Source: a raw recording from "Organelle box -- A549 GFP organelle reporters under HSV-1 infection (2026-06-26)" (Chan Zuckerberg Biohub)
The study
Live A549 human lung adenocarcinoma cells, each well carrying one GFP-tagged organelle marker, are left uninfected or given mCherry-tagged herpes simplex virus 1 (HSV-1) at MOI 3 and imaged on a spinning-disk confocal.

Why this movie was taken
It is one of 32 infected fields (wells B4, C4) with GFP-tagged ACTB, a marker for the actin cytoskeleton; 9 uninfected fields (well A4) are controls. This field is from infected well B4. Top left: GFP-ACTB, a maximum projection that may not span the cells' whole depth. Top right: label-free phase reconstructed from brightfield, one plane. Bottom left: the virus's mCherry, which fills infected cells, one plane. Bottom right: Hoechst (DNA), one plane. There are 7 frames, at 0, 3, 6, 9, 12, 15 and 18 h after virus was added; scale 0.352 µm per pixel. Cells can move, divide or detach unseen between frames. Fluorescence is shown at fixed contrast with gamma 0.7, and the brightest parts can saturate. Bleaching, drift and focus are uncorrected. Fields of one well may overlap and are not independent replicates. The field was not chosen for what it shows.

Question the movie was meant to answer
What, if anything, changes in the actin reporter, cell shape, viral mCherry signal and DNA stain over 18 h after virus is added, and how does this compare with uninfected cells?

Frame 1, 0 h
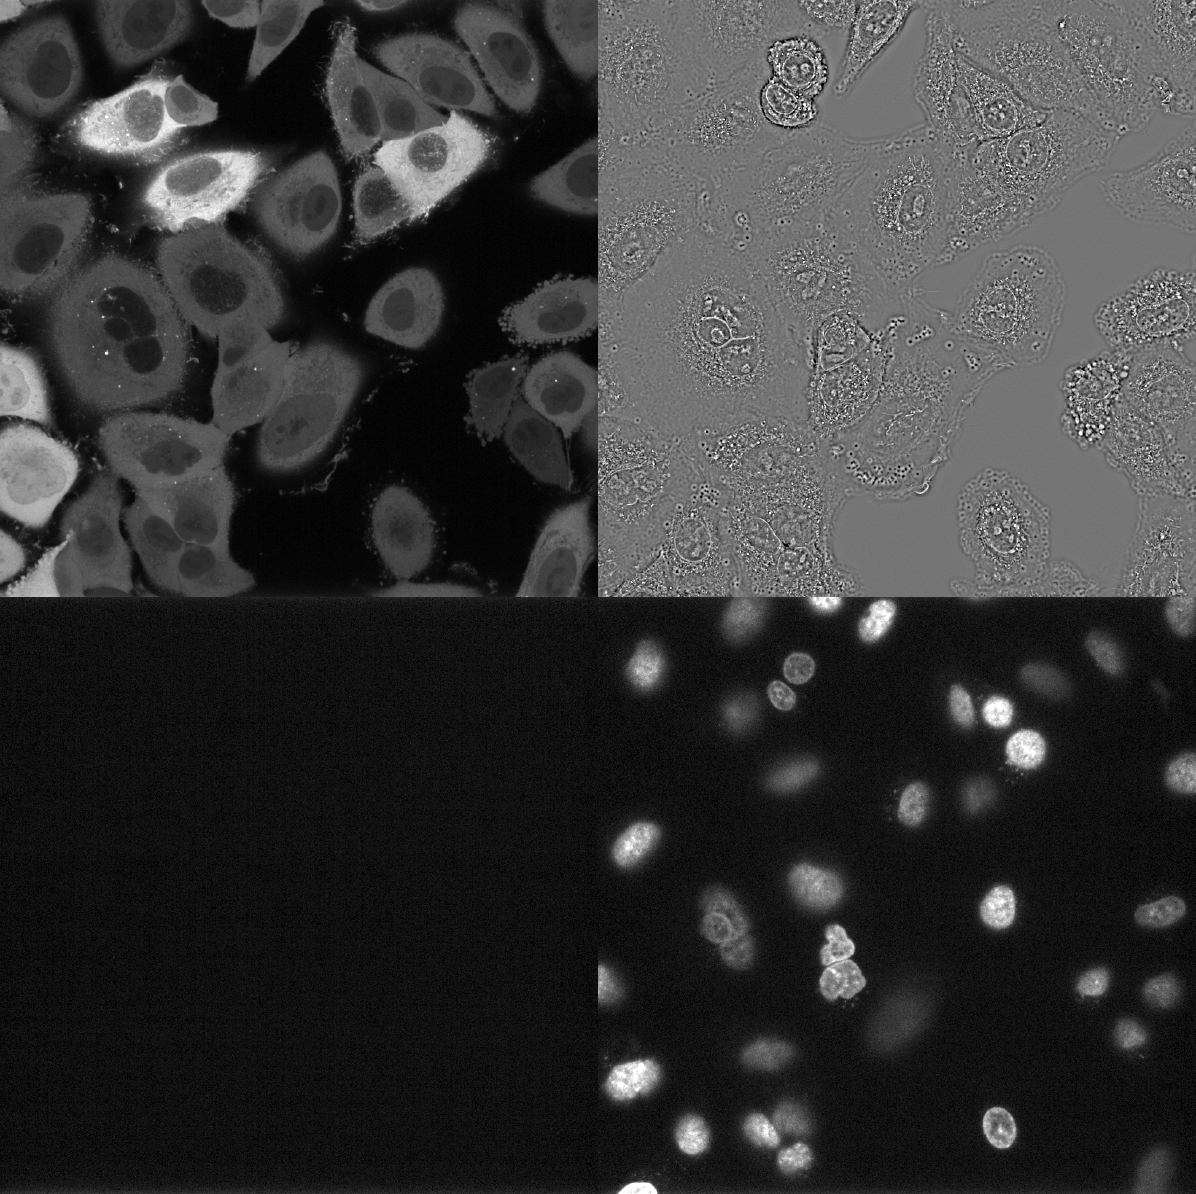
These A549 lung epithelial cells form a patchy sheet, held to the substrate and to each other by a cortex and protrusions built from actin, which cycles between free monomers and filaments. GFP-ACTB enters both pools, so it reports where actin is but not directly how much is polymerised. Here most of it lies diffusely through the cytoplasm and is weaker in the nuclei, with few clear stress fibres. Short spikes and puncta at the free edges are probably filopodia, retraction fibres or adhesion remnants. Expression differs severalfold between cells, so each cell is best compared with itself.

HSV-1 is known to enter by membrane fusion, send its genome to the nucleus and express its genes in a cascade, replicating DNA and assembling capsids there. The experiment asks whether this reshapes actin, cell form and chromatin.

At 0 h no cell shows viral mCherry above background, as expected before viral gene expression. Most cells are flat and spread, with smooth oval nuclei, and phase shows granular cytoplasm around them. A few are already compact and rounded, and several have lobed or multiple nuclei, including one large cell with three nuclear compartments. These features predate any visible infection, so they cannot later be credited to the virus.

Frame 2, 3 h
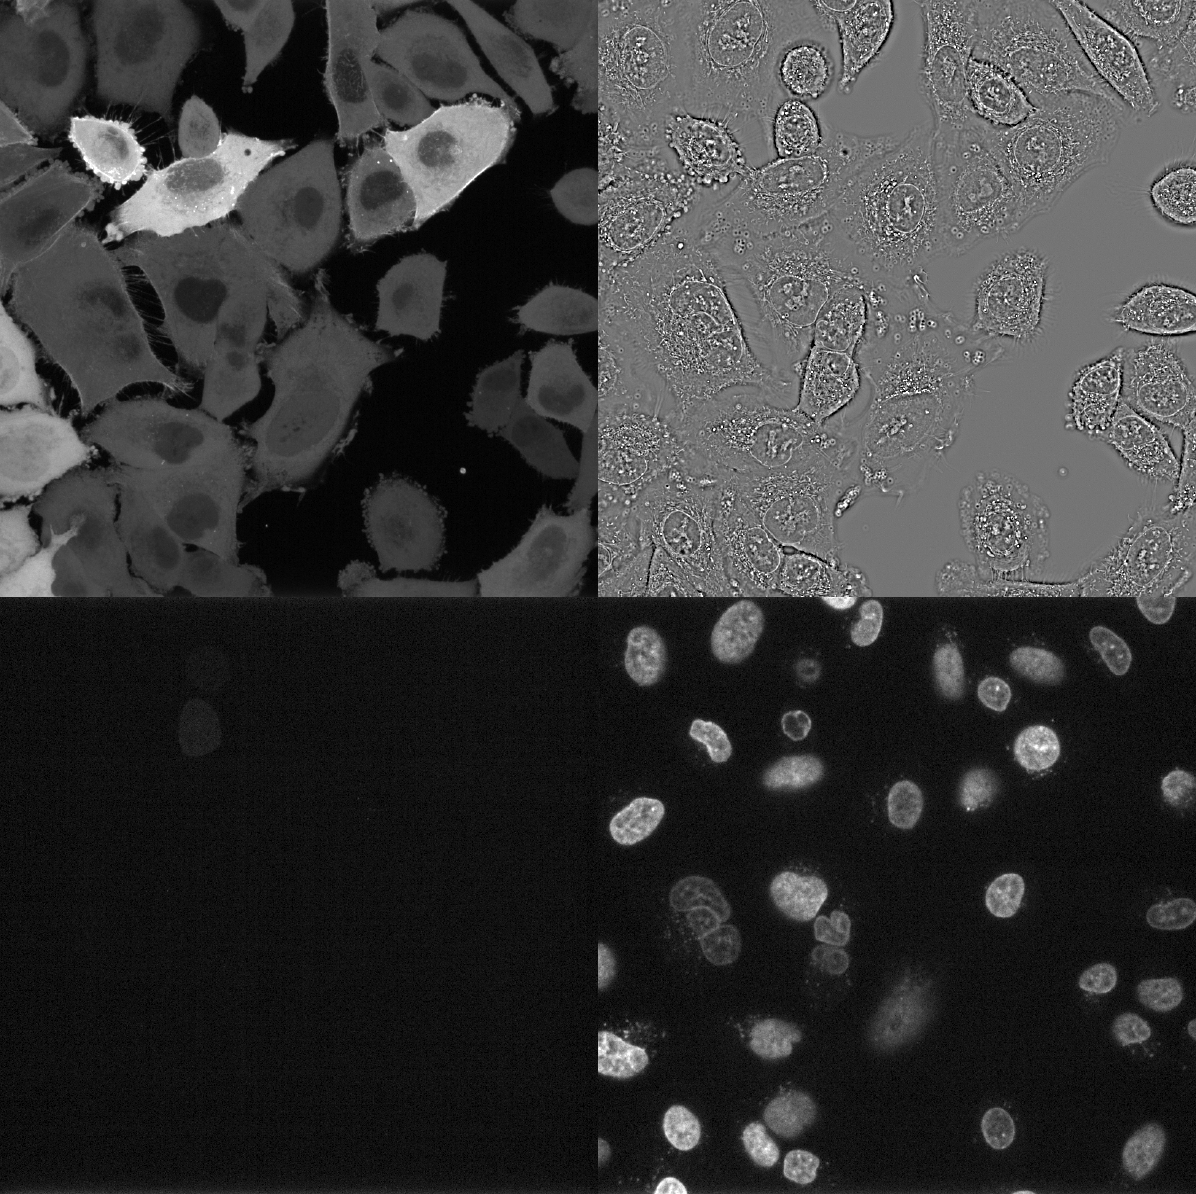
Infected cells begin making viral protein: faint mCherry now fills two compact cells, the same neighbouring pair that was already rounded at 0 h. Their shape therefore preceded detectable expression. Their chromatin looks dimmer and more rim-weighted, but they had some rim at 0 h and focus has shifted, so this is only a hint of nuclear remodelling. The other cells may be uninfected or still below detection.

Meanwhile, mCherry-negative cells rearrange their edges. The large multinucleate cell goes from rounded to angular and draws away from its neighbour, leaving fine, straight GFP-ACTB-containing strands across the gap. These are probably retraction fibres held at old adhesions. One strongly expressing cell shrinks to a compact body fringed with knobs and spikes, and several cells gain a brighter GFP-ACTB rim. Cortical contraction probably outpaces adhesion here, although sharper focus exaggerates the rims. Interphase cells in uninfected fields stay flat over the same 3 h, so ordinary motility is an unlikely cause; early viral signalling or another effect of the inoculum could each explain it.

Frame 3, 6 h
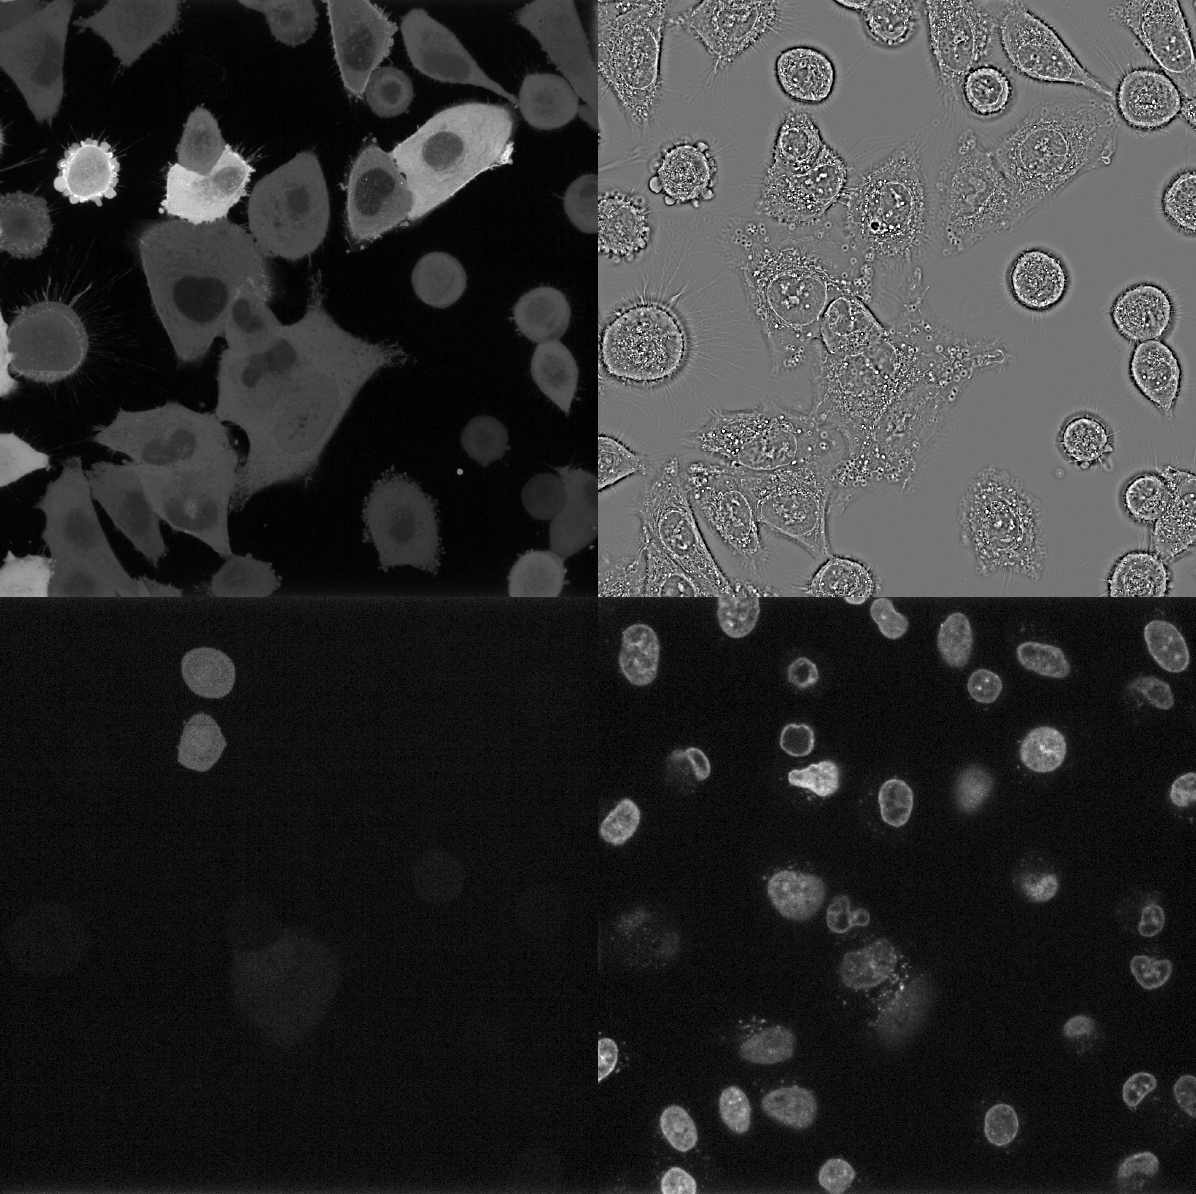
Infection now becomes detectable in more cells, and the sheet breaks apart as many cells round up, cutting the area they cover from about 70% of the field to about 45%. Uninfected sheets do not retract over this time. The original mCherry-positive pair is clearly brighter, so viral protein is accumulating. Their Hoechst has become a sharp rim around a dark interior, which strengthens the 3 h hint of nuclear remodelling; in other HSV-1 infections, growing replication compartments push host chromatin outward [PMC6832731].

Faint mCherry also appears in what is probably the large multinucleate cell, in an isolated cell that was angular at 3 h, and in part of the central cluster. The first two are now round; the isolated cell has halved its footprint. The multinucleate cell has pulled in past a halo of long GFP-ACTB-containing retraction fibres, implying contraction and adhesion loss that began before its mCherry was detectable.

Rounding does not track mCherry strictly: the bright spiky cell now blebs without visible mCherry, while the large flat central cell is faintly positive and spread. The lower of two compact cells beside it at 3 h has lost its border. Its nucleus now lies inside the large cell's outline, with similar mCherry over both nuclei: probably fusion, although overlap is possible.

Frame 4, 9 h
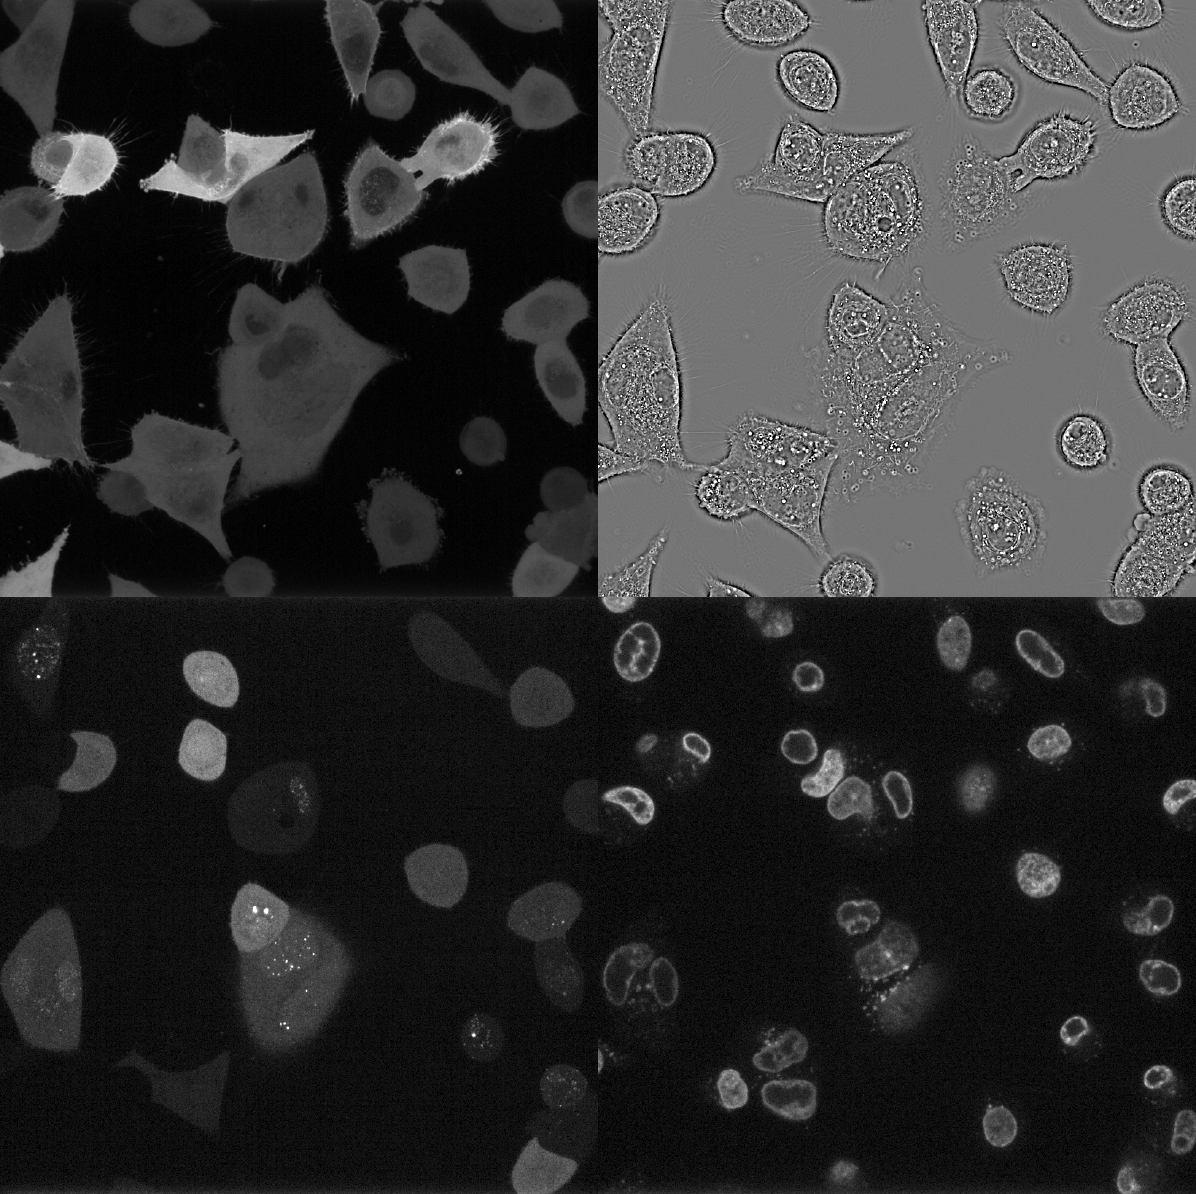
Viral gene expression now spreads to most cells, roughly two thirds of those with a readable nucleus, and in several becomes concentrated in the nucleus. mCherry forms bright puncta over nuclei in the central cluster and the upper-left cell, and the multinucleate cell shows nuclear patches. These may mark sites of viral replication or capsid assembly, but the tagged protein is not named. Many mCherry-positive cells also now show rimmed, internally cleared Hoechst, consistent with expanding replication compartments; a spread mCherry-negative cell keeps an evenly stained nucleus.

Rounding proves reversible in single cells, though the sheet does not recover and covers slightly less area than at 6 h. The multinucleate cell respreads into an angular, spike-fringed form as its mCherry rises, the isolated round cell regains corners, and the blebbing cell, now mCherry-positive, loses its blebs. Their 6 h rounding was therefore not terminal collapse. Conversely, a strongly GFP-ACTB-expressing cell without visible mCherry contracts, leaving two tethers to its neighbour.

Above the cluster, two neighbours now share one outline around two nuclei, only one with mCherry puncta: probably fusion or overlap.

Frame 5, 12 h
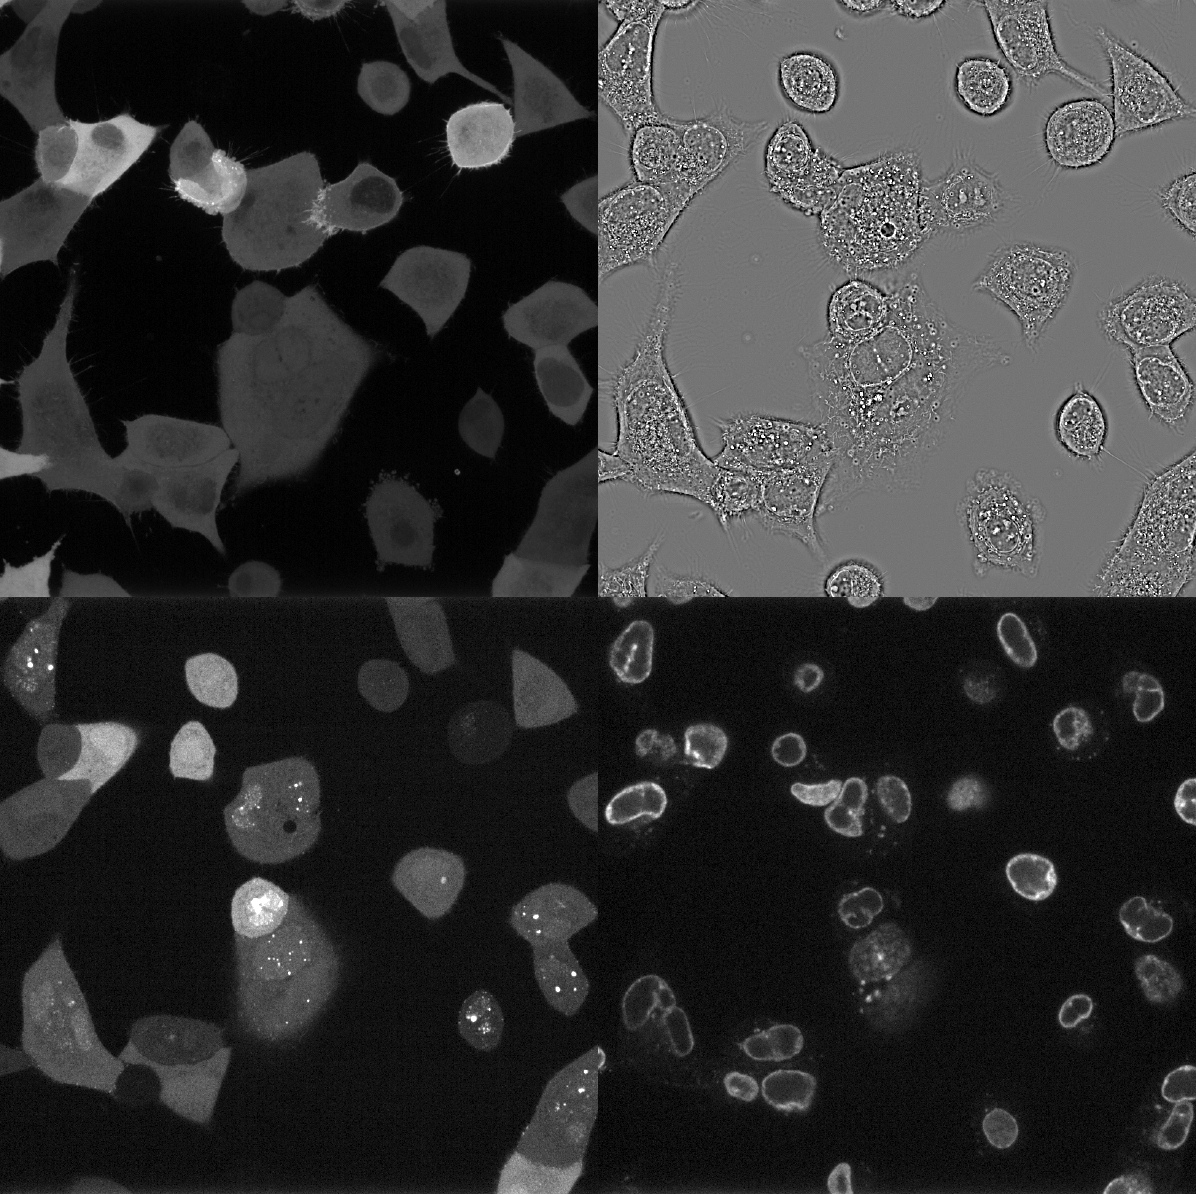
Viral expression deepens, and infected nuclei continue to remodel. mCherry puncta enlarge and brighten in several cells, and the small rounded cell in the central cluster now has a large nuclear patch, perhaps coalescing replication or assembly sites. The isolated angular cell's chromatin changes from granular to a smooth rim; the spread mCherry-negative cell keeps an evenly stained nucleus.

Above the cluster, both nuclei in the shared outline now carry puncta within evenly filled cytoplasm. This favours fusion or a binucleate cell over overlap. The central cluster's unequal mCherry levels instead suggest at least two separate cytoplasms.

Shape still does not follow infection simply. The bright GFP-ACTB cell at upper left respreads as mCherry rises, and the multinucleate cell grows a long tapered process. The tethered cell separates, rounds up and gains faint mCherry. Another bright GFP-ACTB cell contracts into a knobbly, actin-rich body without visible mCherry, while the original pair stays compact. Contractility and adhesion apparently remain dynamic, with no uniform actin collapse.

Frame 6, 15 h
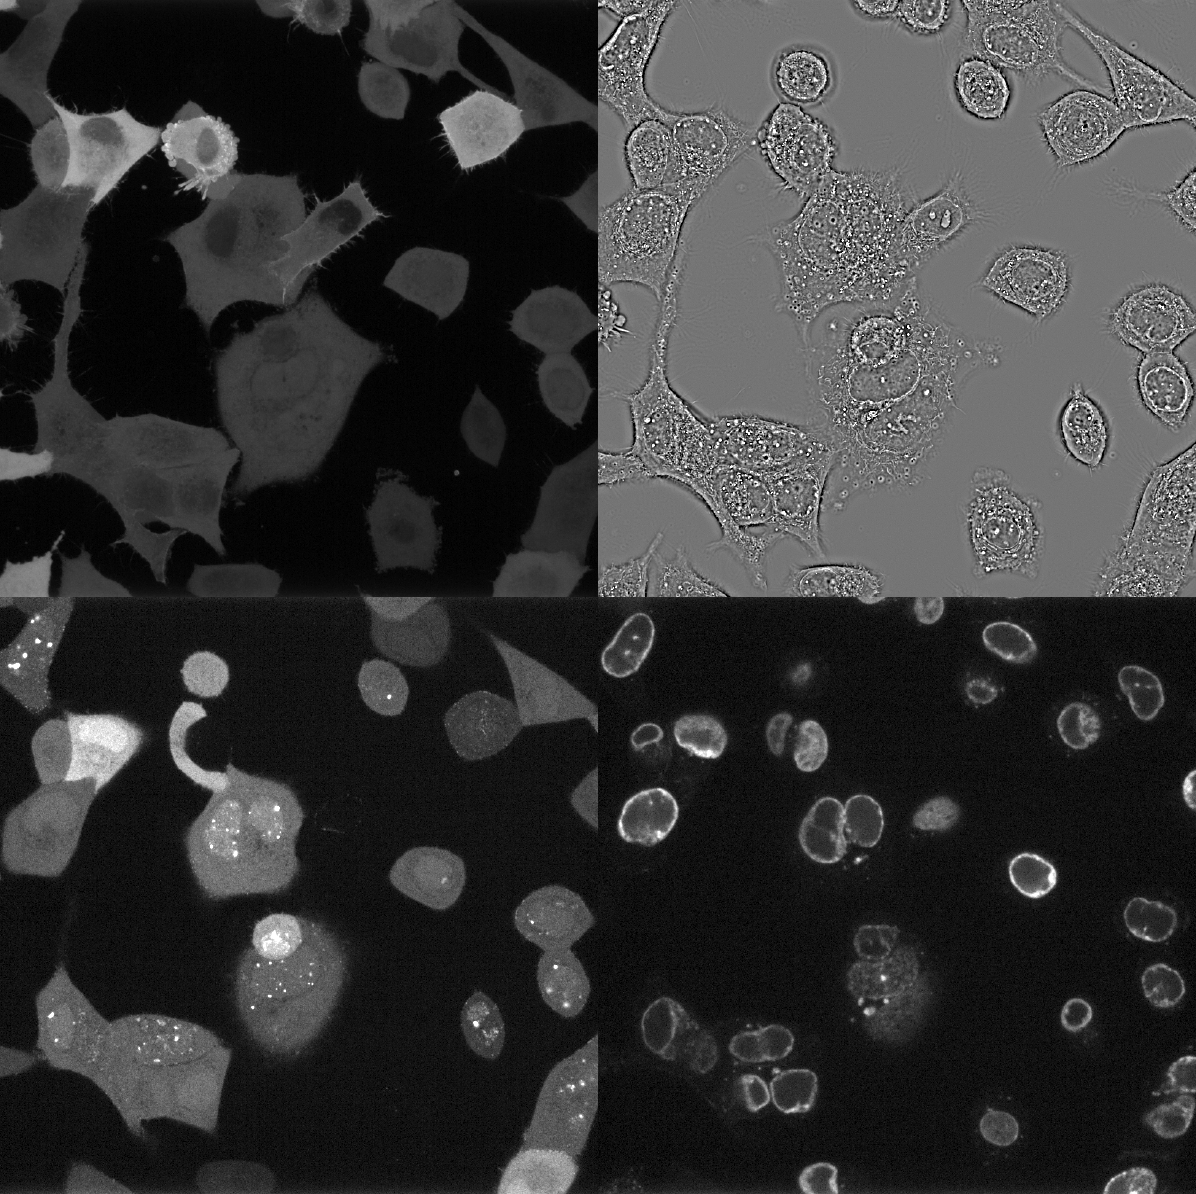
Late-expressing cells catch up in viral protein. At lower left, the multinucleate cell and its three neighbours had distinct mCherry levels at 12 h, and the small one was almost negative; they now lie within about 25% of each other. Some GFP-ACTB steps between them have softened, which could mean joined cytoplasms, since viral glycoproteins drive fusion in other HSV-1 infections. But a seam still separates the oval cell from the cell below it, and the small cell's area stays dimmer in GFP-ACTB, so separate cells reaching similar levels are as plausible. Contact alone does not equalise neighbours: sharp mCherry steps persist at upper left and around the small central cell.

Replication probably continues, as the nuclei of the two-nucleus cell enlarge, with rimmed Hoechst around cleared interiors, and puncta multiply in the oval cell's nucleus. In the large central cell, GFP-ACTB over the smaller nucleus has risen from about half the cytoplasmic level at 6 h to equal it, so its nuclear exclusion weakens.

The actin-rich knobbly cell, still without visible mCherry, presses into one member of the original pair, which bends into a crescent around it. The spread mCherry-negative cell elongates, its chromatin still even. The formerly tethered cell respreads as its mCherry rises, so infected cells still remodel actin and adhesion.

